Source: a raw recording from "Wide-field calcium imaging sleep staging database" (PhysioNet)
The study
The collection holds widefield GCaMP recordings of 12 mice at 16.81 Hz, with each 10 s epoch scored by the authors as wake, NREM sleep, REM sleep or artefact. It pairs cortical calcium imaging with sleep staging.

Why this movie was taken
It is one recording of many, from mouse Ms3; this minute was picked to hold a change of state if there was one, not for what it shows, and may be uneventful. It is a single view of the whole dorsal cortex, front apparently up; single cells are not resolved. Grey level reports the GCaMP calcium signal as processed by the authors: mid-grey is baseline, white +1.6%, black -1.6%; outside the brain is black. Contrast is fixed for this movie but differs between movies. The whole-brain mean appears to have been removed, so shared slow waves are hidden and regions can look opposed. The 504 frames cover 0 to 60 s (about 0.12 s apart), each the mean of 2, enlarged 4-fold. Scale, exact genotype and any stimulus are not stated. Scored states: awake 0-30 s, NREM sleep 30-50 s, awake 50-60 s.

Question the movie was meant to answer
How is calcium activity distributed across the dorsal cortex over this minute, and does its pattern differ, or not, between the scored states?

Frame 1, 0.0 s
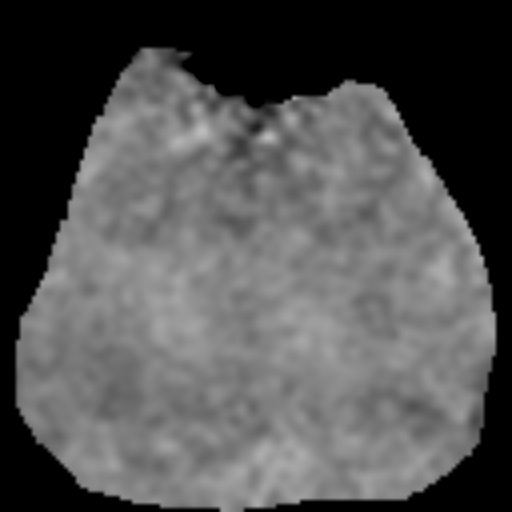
The mouse's dorsal cortex is awake by the authors' scoring, and its two hemispheres are close to baseline relative to the whole-brain mean. Motor and frontal areas should lie toward the front, somatosensory areas at mid-cortex and to the sides, retrosplenial cortex along the rear midline, and visual areas behind and lateral; these assignments come from general anatomy, as no atlas is drawn. GCaMP brightens when calcium enters active neurons, so each point pools spiking and synaptic activity from many cell bodies and processes.

In wakefulness, neuromodulators such as acetylcholine and noradrenaline keep cortical neurons depolarised and their firing relatively desynchronised. In NREM sleep that drive falls, and neurons alternate together between active and silent periods, often as travelling slow waves. The experiment asks whether regional patterns change as this mouse falls asleep and wakes. Subtracting the mean hides activity shared everywhere, so only regional differences remain.

Here those differences are small: mid-cortex is faintly above the mean on both sides, and the posterolateral, probably visual, cortex is faintly below it. Such rough bilateral symmetry would fit callosal and shared thalamic coupling, but one frame cannot establish it. The sharp speckle at the frontal margin is probably vessel, motion or low-signal noise.

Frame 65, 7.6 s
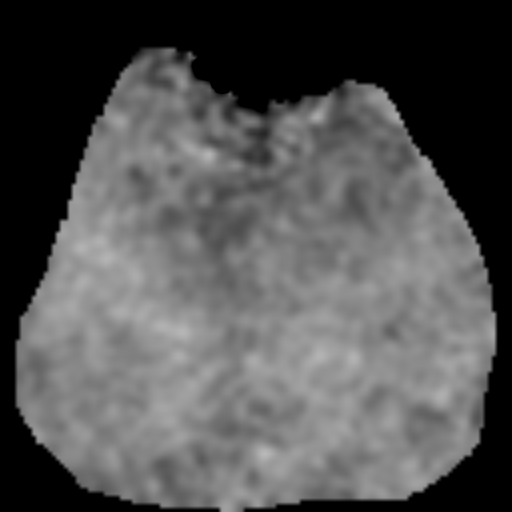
The awake cortex keeps shifting its balance between front and back by a fraction of a percent, without settling into a fixed pattern. At 1.3 s the posterior cortex, probably parietal and visual, rises above the mean on both sides. From 2.5 to 5.1 s the posterolateral cortex of one hemisphere is below it while the rear midline, probably retrosplenial, is slightly above. Around 4.4–5.0 s probable motor cortex rises, by up to 0.4% in one hemisphere and less in the other, with medial parietal cortex slightly low. Near 7.5 s the opposite balance appears within a few tenths of a second: medial frontal cortex, probably secondary motor, is low, and somatosensory and parietal areas are 0.3–0.5% high.

The posterior rise and the frontal dip are both roughly bilateral, which supports the callosal or thalamic coupling suggested earlier, but the one-sided phase shows that the hemispheres do not always match. Such swings probably reflect changing local input during quiet wakefulness or movement; behaviour is not shown. With the mean removed, a frontal dip could equally be a rise elsewhere.

The brief brightening at the frontal midline (2.5–3.8 s) lies within the noisy margin, so it is weak evidence of firing.

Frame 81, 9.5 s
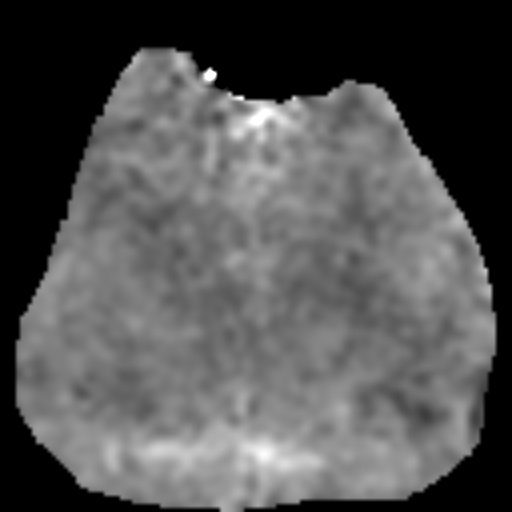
The awake cortex gives up the balance it had at 7.6 s. The bilateral frontal dip, probably in motor cortex, is deepest at about 8.0–8.2 s and lingers farther back to about 8.9 s. The parietal and somatosensory areas that were high have largely lost their lead by 9.2–9.5 s, and relatively low signal extends into mid-cortex. This front-to-back shift over about a second could reflect activity passing between connected areas, or separate areas changing in turn; no clear wavefront shows which.

Meanwhile, the frontal midline brightens from 8.6 s and a transverse band along the rear edge strengthens from 8.9 s, both persisting to 9.5 s. Their positions resemble large venous sinuses, so blood-volume change or brain movement, perhaps with a postural shift, may explain them better than local firing. The frontal brightening follows the peak of the front-to-back contrast by about a second, a delay that would suit a vascular response to cortical activity.

The frontal brightening's return and persistence make random noise less likely than I suggested, though they do not make it neuronal. One posterolateral patch stays low from 8.2 s, again showing hemispheric asymmetry.

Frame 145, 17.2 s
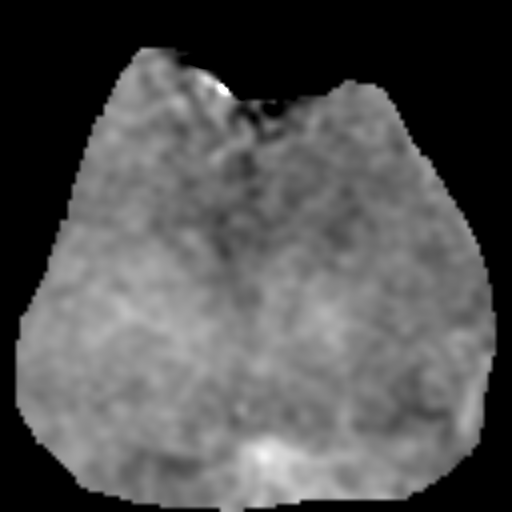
The awake cortex returns to a front-to-back contrast it showed at 7.6 s: medial frontal areas, probably motor, fall below the mean while parietal and somatosensory areas of both hemispheres rise above it. It does so at 12.0 s and again at 17.2 s, with a weaker or different balance between, including low lateral cortex at 13.4 s and near-uniformity at 14.7–15.9 s. With the earlier one, the contrast has now peaked three times, 4–5 s apart. That is slower than delta waves, and three events do not make a rhythm. The recurrence suggests a preferred network configuration, perhaps coordinated through corticocortical and thalamic connections and changing with arousal or movement.

Brief disturbances along the rear edge at 13.7 and 16.9 s suggest small brain shifts, the second just before the 17.2 s contrast, so movement is a candidate trigger for that one. The frontal midline flips between bright (9.5, 13.4 s) and dark (12.0, 14.7, 17.2 s), while the rear midline stays bright, so one shared movement explains them poorly. The posterolateral patch is not constantly low. It nears the mean at about 11 and 16 s and darkens again around each contrast, so a vessel or local activity tied to that contrast could explain it.

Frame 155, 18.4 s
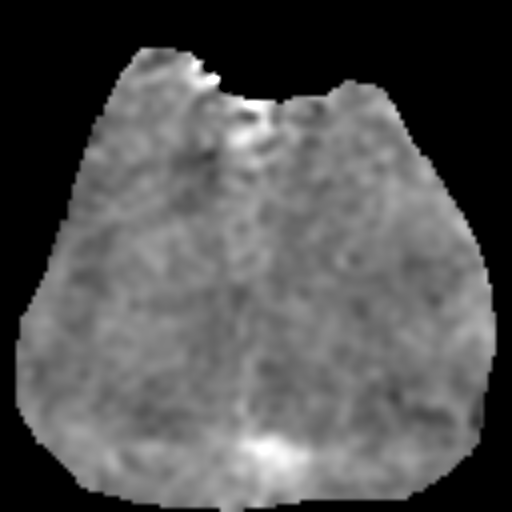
The awake cortex again gives up its front-to-back contrast, over about a second. The medial frontal dip, probably in motor cortex of both hemispheres, holds near -0.4% through 17.8 s and reaches slightly farther back near the midline. It halves by 18.0 s and keeps weakening to 18.4 s. The parietal and somatosensory lead, by contrast, has been falling steadily since about 17.1 s and is at or just below the mean by 18.3 s. The two ends of the contrast therefore do not switch together, so a single abrupt change in thalamic or callosal drive is not required. Calcium clearing and slow GCaMP decay could shape the posterior fall. Mean subtraction cannot tell whether frontal neurons became more active or parietal neurons less.

The frontal midline brightens from 18.0 s and a fainter strip runs back along the midline by 18.4 s. This narrow path fits the sagittal sinus. Its brightening has now followed each of three contrasts (8.0, 12.3, 17.4 s) by roughly a second. In other awake and anaesthetised mice, blood oxygenation follows cortical GCaMP by about 0.6–1.5 s (PMC5648115), so a delayed vascular signal is more likely than movement. The rear transverse band brightens earlier, from 17.4 s, and so probably has another cause.

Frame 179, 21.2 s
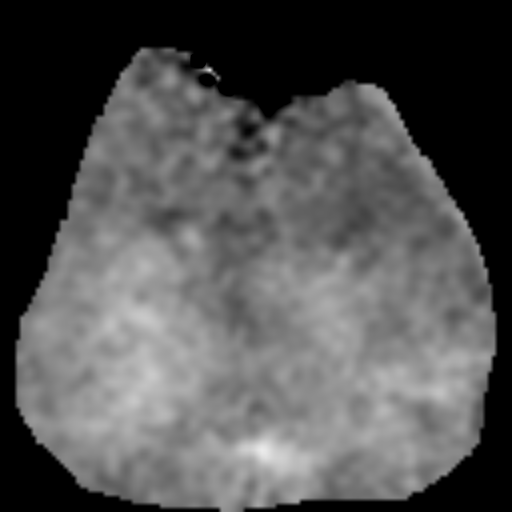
The awake cortex swings through the opposite balance and then returns to its recurring front-to-back contrast. At 18.8–19.0 s somatosensory and parietal cortex, probably including medial retrosplenial areas, falls 0.3–0.4% below the mean on both sides. Probable motor cortex is only back near the mean, with lateral frontal cortex of one hemisphere slightly above it. This largely evens out by 19.8–20.3 s. A frontal dip then emerges by 20.8 s and is clear at 21.2 s, with somatosensory, parietal and posterolateral cortex above the mean. The dip now reaches farther laterally, especially in one hemisphere, so the pattern recurs without repeating exactly.

Passing through both opposite states suggests that frontal and posterior networks trade relative activity, perhaps as arousal or movement changes. Mean subtraction could exaggerate this opposition, and here the change is mainly posterior.

By 18.8–19.3 s the bright midline strip broadens beside the midline, so the sagittal sinus alone explains it less well than I suggested. The rear midline stays bright but weakens as the frontal midline darkens, and a vascular contribution remains possible in both.

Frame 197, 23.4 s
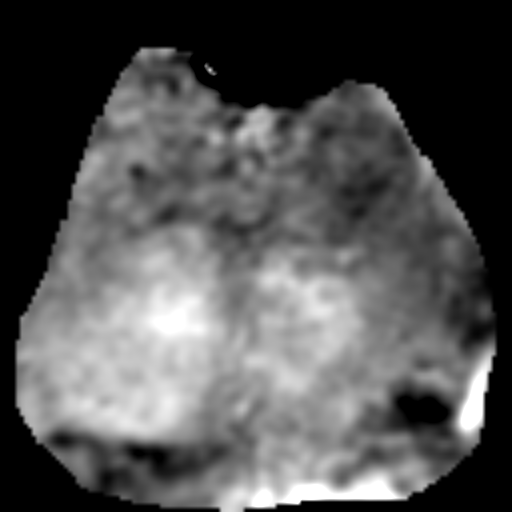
The awake cortex intensifies its front-to-back contrast, then shifts abruptly into a broader pattern, probably with movement. From 21.6 to 22.3 s the medial frontal dip deepens to about -0.7% as a band across both hemispheres, probably motor cortex, while medial somatosensory and parietal areas stay above the mean. Between 22.7 and 23.1 s visual and parietal cortex of one hemisphere jumps to 0.7–1.0%, somatosensory cortex climbs on both sides, and the caudal part of the motor band rises sharply. By 23.4 s both sides are high, with frontal and one lateral area relatively low.

Sharp extremes along the rear and one lateral edge follow, from about 23.1 s, suggesting brain movement or blood-volume change. The posterior jump begins about 0.3 s before them, so displacement alone does not explain it. In other mice, facial movement accompanies raised somatosensory and motor calcium (PMC9653484), so feedback or rising arousal could drive the surge, but behaviour is not shown. The posterolateral streak darkens and widens with the extremes, favouring a vessel.

The frontal midline brightens while the dip deepens, peaking near 22.7 s. It therefore brightens even while a contrast continues, as a delayed response to the contrast's onset might.

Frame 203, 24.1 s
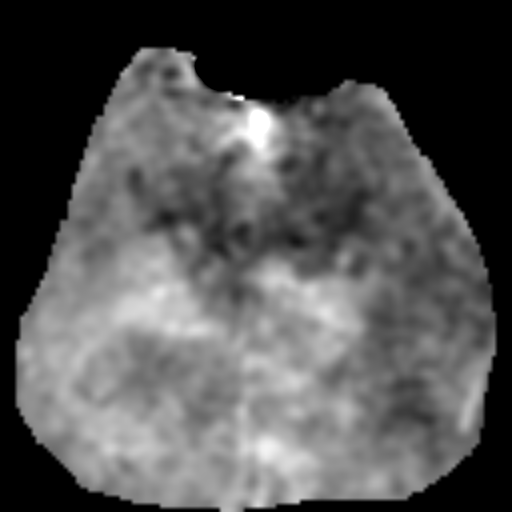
The awake cortex lets its broad surge subside, with parietal cortex of one hemisphere leading. Somatosensory and parietal signal peaks around 23.5 s. The parietal cortex of the stronger hemisphere then falls to near the mean by 24.1 s, while visual cortex behind it keeps about a third of its peak. An oblique band, probably medial somatosensory cortex, keeps about 0.8%. The other hemisphere keeps its medial lead with less of this split. Decay over several tenths of a second fits calcium clearing and GCaMP releasing it as firing falls, though mean subtraction could contribute.

The extremes along the rear edge largely fade by 23.9 s, as expected if a brief movement or blood-volume change was ending. Because the somatosensory band outlasts them, it is more likely to be neuronal, perhaps lingering body feedback. The posterior rise also began before the extremes, which favours a neuronal share there too.

Medial frontal cortex, probably motor, settles into a bilateral dip, so the recurring front-to-back contrast returns. The frontal midline climbs from about 23.6 s and is bright by 24.1 s within that dip, again after the peak of the contrast, as a delayed venous signal would.

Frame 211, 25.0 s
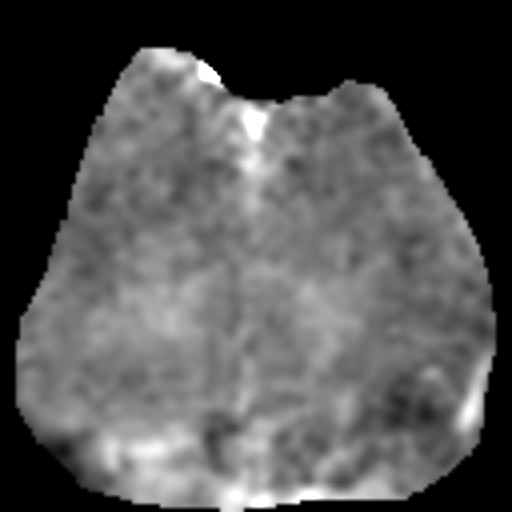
The awake cortex lets its front-to-back contrast run down over about 0.8 s, then probably undergoes another brain movement. The frontal dip, probably motor, and the medial somatosensory lead weaken together from 24.1 to 24.7 s, apart from a short partial return of the dip at 24.6 s. Roughly paired somatosensory patches still stand out at 24.9–25.0 s, at about 0.4% in the stronger hemisphere. The gradual bilateral fade fits falling local activity plus slow GCaMP decay, although subtraction may link the two areas' changes.

At 24.9 s the rear and one lateral edge brighten abruptly while the opposite posterolateral corner darkens. Opposite signs at facing edges suggest a small brain shift, with blood volume possibly contributing. No broad somatosensory surge accompanies it, so edge disturbance alone need not produce one; this modestly favours a neuronal source for the 23.0 s surge. The frontal midline stays bright throughout as a narrow strip, strongest near 25.0 s and so rather more than a second after the surge, favouring a delayed signal in the sagittal sinus.

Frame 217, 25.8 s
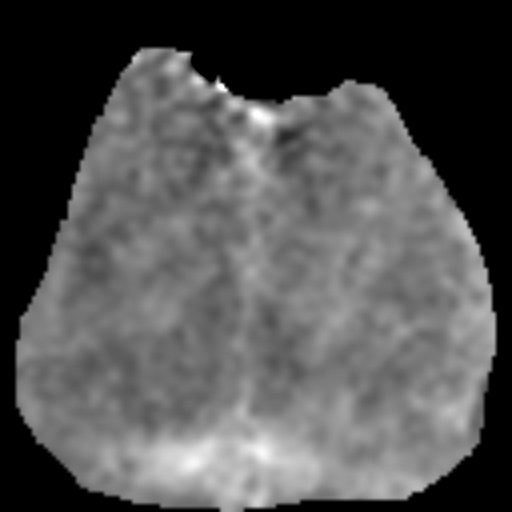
The awake cortex recovers from the probable movement, but its rear midline responds more slowly than its edges. The lateral bright edge and the neighbouring dark posterolateral patch largely fade by 25.3 s, as expected when a brief brain shift ends. The rear transverse band instead strengthens to about 25.4 s, more in one hemisphere, and is only partly faded by 25.8 s. Its persistence makes displacement alone unlikely; venous blood-volume change is plausible, as is firing in posterior retrosplenial cortex or exposed midbrain.

Just ahead of the band, parietal and medial visual cortex of the same hemisphere drops to -0.3 to -0.4% at 25.4–25.5 s, nears the mean briefly at 25.7 s, and is low again, with weaker lows opposite, at 25.8 s. The posterior cortex thus appears to be sinking after its surge rather than settling. Mean subtraction may contribute, but would not by itself confine the low there.

The paired somatosensory patches linger weakly until about 25.5 s. The frontal midline weakens, leaving a thin line along the whole midline, which further supports the sagittal sinus.

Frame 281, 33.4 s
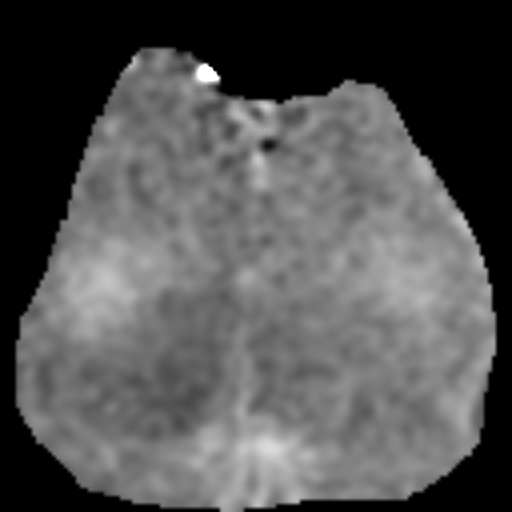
The cortex passes from scored wakefulness into NREM sleep at 30 s, with no abrupt regional switch at that boundary. While still scored awake, it takes up the opposite balance seen at 18.8 s: at about 27 s parietal cortex of both hemispheres lies 0.4% below the mean, with visual cortex low in only one, and frontal areas are above it. The parietal low clears by about 28 s. A weaker low across caudal motor and somatosensory cortex then takes its place from 28.3 s and continues through the boundary to 30.9 s.

In early NREM, paired lateral patches, probably in somatosensory cortex, rise from about 31.7 s and stay raised through 33.4 s, near 0.45% in one hemisphere and 0.2–0.4% in the other. They sit farther to the side than the waking medial lead. Thalamocortical or callosal drive could pair them. Lasting nearly two seconds, they are too long for one delta-range active period and for a single twitch, though repeated twitches or a brief arousal remain possible. By 33.4 s medial parietal cortex of the stronger hemisphere is low.

One episode cannot make this a sleep signature, and synchronous slow waves would be hidden by mean subtraction. The rear midline stays bright across the boundary, so it does not track state.

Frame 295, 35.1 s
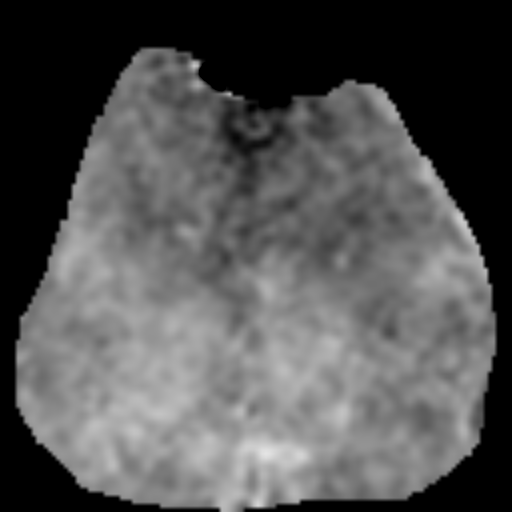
In scored NREM sleep, the cortex now reverses its regional balance every few tenths of a second. Parietal and visual cortex, low mainly in one hemisphere at 33.4 s, rises on both sides by 34.0 s, falls again by 34.2 s, and shows paired posterolateral lows at 34.8 s. By 35.1 s it is broadly raised while medial frontal cortex, probably motor, dips on both sides. At 34.5 s paired mid-cortical areas dip instead.

Such rapid reversals would fit delta-range slow waves, with areas entering active and silent periods at slightly different times; only that difference survives mean subtraction. They are not proof of sleep, however. Rapid regional fluctuation at 34–35 s is about a third above this minute's typical level so far, yet the awake cortex matched it around 22 s. No travelling front is evident.

The lateral somatosensory lead, briefly lost at 34.0 s, returns at 34.2–34.5 s, making a single twitch still less likely. The front-to-back contrast at 35.1 s resembles the waking one, so it is not exclusive to wakefulness and need not reflect movement. The frontal midline darkens too, perhaps partly vascular.

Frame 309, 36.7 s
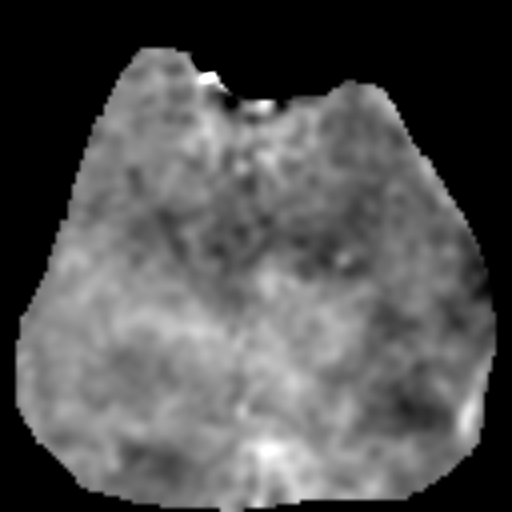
In scored NREM sleep, the cortex now holds one front-to-back balance for about 1.6 s. The rapid fluctuations do not stop at once: posterior cortex keeps rising and falling every few tenths of a second on top of the contrast until about 35.9 s, then quietens. The low zone, probably motor cortex, changes shape. It covers most of medial frontal cortex at 35.1–35.3 s, weakens toward 35.9 s, then deepens by 36.5 s as a band across both hemispheres just ahead of somatosensory cortex, while the most anterior cortex rises. Frontal and caudal motor areas may change activity at different times, but the front's recovery and the band's deepening do not trace a clear travelling wave. The contrast also outlasts a single delta-range silent period.

Medial somatosensory cortex stays raised behind the band, much as in wakefulness, further weakening any state-specific reading.

By 36.7 s one posterolateral area darkens beside a bright edge, and a rear strip in the other hemisphere flips from bright to dark. These probably reflect slight movement or blood volume.

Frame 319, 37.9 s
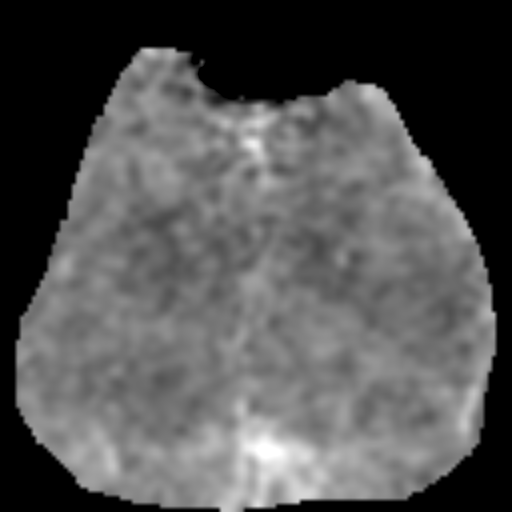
In scored NREM sleep, the cortex lets its front-to-back contrast run down after holding it for about two seconds. The low band across both hemispheres, probably caudal motor cortex, stays deep through 37.1 s. It then fades between 37.3 and 37.7 s together with the medial somatosensory lead, leaving only diffuse, paired lows at 37.9 s. Motor neurons may be resuming firing after a silent period, while calcium clears from less active somatosensory cells, but mean subtraction could link the two changes. The waking contrast faded at a similar pace from 24.1 to 24.7 s, so neither the pattern nor its decay separates the states here.

The dark posterolateral area fades over about a second, while its neighbouring edge stays bright, so the single slight movement I suggested explains them poorly; slower blood-volume or local activity changes are possible.

The frontal midline flares at 37.6 s, then narrows to a line, again favouring the sagittal sinus. The rear midline stays bright.

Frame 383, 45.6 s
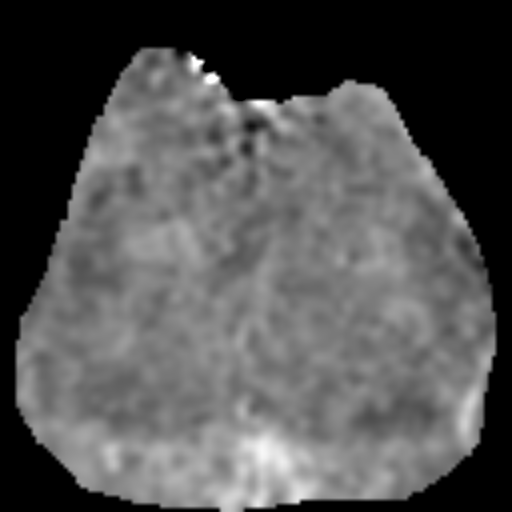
In scored NREM sleep, the cortex completes a full swing through regional balances already seen in wakefulness, so neither direction identifies sleep here. From 38.5 to 40 s parietal and visual areas are low by 0.3–0.5%, more strongly in one hemisphere, while frontal cortex is slightly above the mean at times, much as at 18.8 and 27.1 s. From about 41.4 s motor cortex dips and posterior cortex rises together; the motor low deepens to a bilateral band at 42.1–42.5 s and is still visible at 43.1 s. The contrast nearly evens out by 45.6 s, leaving weak paired mid-cortical patches, probably somatosensory.

This contrast peaks about 5.5 s after the one at 36.9 s, close to the 4–6 s spacing in wakefulness. That is much slower than delta waves, so single slow waves are an unlikely cause; a slower fluctuation in network or arousal drive fits better.

At 41.7 s the frontal midline darkens into a wedge tapering backward, gone by 43.1 s. It follows the posterior low by 1–2 s, a delay that fits a vascular response along the sagittal sinus, where extra blood would absorb light. The rear midline stays bright throughout, so a blood-volume change shared by both sites is unlikely.

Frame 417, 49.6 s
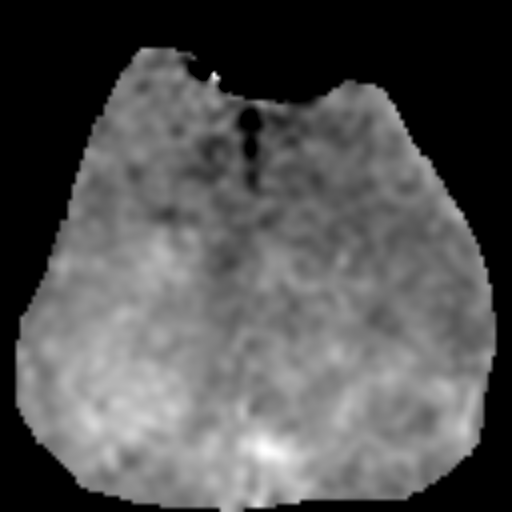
In late scored NREM sleep, the cortex holds parietal and visual areas relatively low for about 1.7 s, then moves to the opposite balance in steps. The bilateral posterior low, about 0.3%, is clear from 46.8 to 48.0 s. It then weakens, becoming stronger in one hemisphere by 48.3 s, and has almost gone by 48.7 s. A flicker of parietal and somatosensory low returns at 48.8–48.9 s and lasts only about 0.2 s. Posterior cortex rises from about 49.3 s and by 49.6 s is raised on both sides, most strongly in the hemisphere that had stayed lower, while medial frontal cortex, probably motor, is low.

The low lasts too long for a single delta-range silent period, so a slower change in posterior drive is more likely. Arousal could also begin before the scored change at 50 s, since epochs last 10 s; similar reversals in both states leave this open.

The frontal midline again darkens into a backward-tapering wedge, deepest at about 49.5 s. It comes some two seconds after the middle of the posterior low, as at 41.7 s, so a delayed vascular response in the sagittal sinus is plausible.

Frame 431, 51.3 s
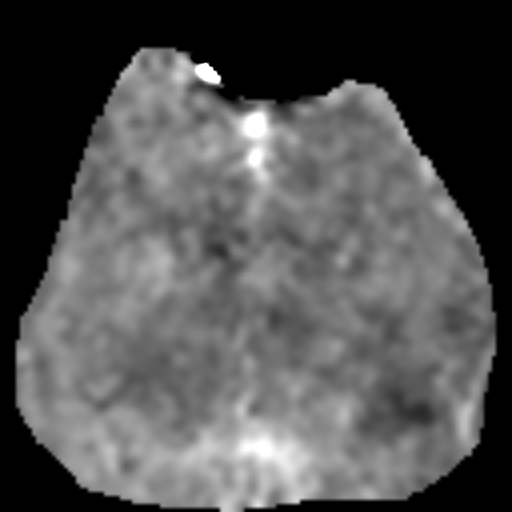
The cortex reaches its strongest front-to-back contrast since 23.5 s just as scoring changes from NREM sleep to wakefulness. It builds from about 49.3 s and peaks at 50.1–50.2 s: somatosensory cortex rises on both sides (to 0.5% in one hemisphere), visual cortex of one hemisphere to 0.7%, and probable motor cortex falls to about -0.6%. The frontal low gathers into a bilateral band, probably caudal motor cortex, through 50.2–50.7 s, much like the NREM band at 36.5 s. Visual cortex of one hemisphere stays raised until about 51.0 s. By 51.3 s the band has mostly faded and parietal areas are slightly low on both sides.

This timing would suit an arousal, perhaps with movement, that begins shortly before the scored change. The pattern itself also occurs in established sleep and wakefulness, so it does not mark awakening by itself, and a brain-wide rise in arousal would be hidden by mean subtraction. The fine curved outlines within the band could be vessels, so blood volume may contribute.

The frontal midline's dark wedge vanishes by 49.9 s and the midline is bright by 50.8–51.3 s, again about a second after the contrast peaks. That repeated delay favours a vascular response over movement. One posterolateral patch is low from about 50 s.

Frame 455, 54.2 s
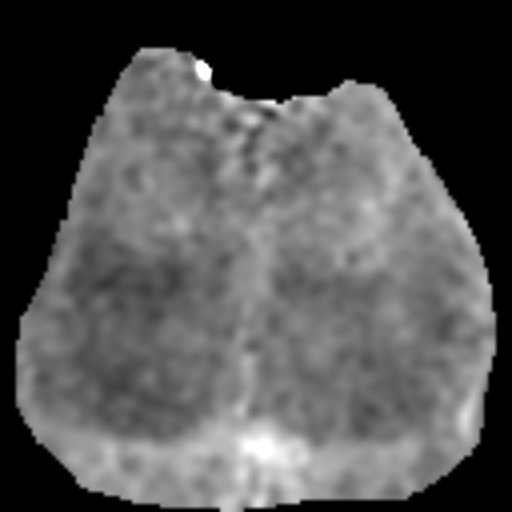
The awake cortex evens out, then builds a low that is mainly lateral. By 52.2 s the remnant of the caudal motor band has gone and most areas are near the mean. Lateral cortex of one hemisphere, probably lateral somatosensory, has been drifting down since about 51.5 s and reaches -0.4 to -0.5% by 54 s; visual cortex on both sides settles near -0.3% from about 52.9 s. Medial parietal cortex stays close to the mean until 54.0 s. Only at 54.2 s does the low cover medial somatosensory and parietal cortex too, deeper in one hemisphere, with lateral frontal cortex slightly high. Earlier dips there lasted only a frame or two, so this broad form cannot yet be called a lasting spread toward the midline.

Waning sensory or thalamic drive could lower lateral and visual areas together, but with the mean removed, rising frontal activity would look similar.

The low stops abruptly at the rear band, which probably lies over a sinus or non-cortical tissue, making posterior retrosplenial firing a less likely source there. The frontal midline's brightness fades by 52.2 s, before the posterior decline, so the two appear separate. The posterolateral patch recovers from about -0.7 to -0.25% by 52.2 s before the broader decline includes it.

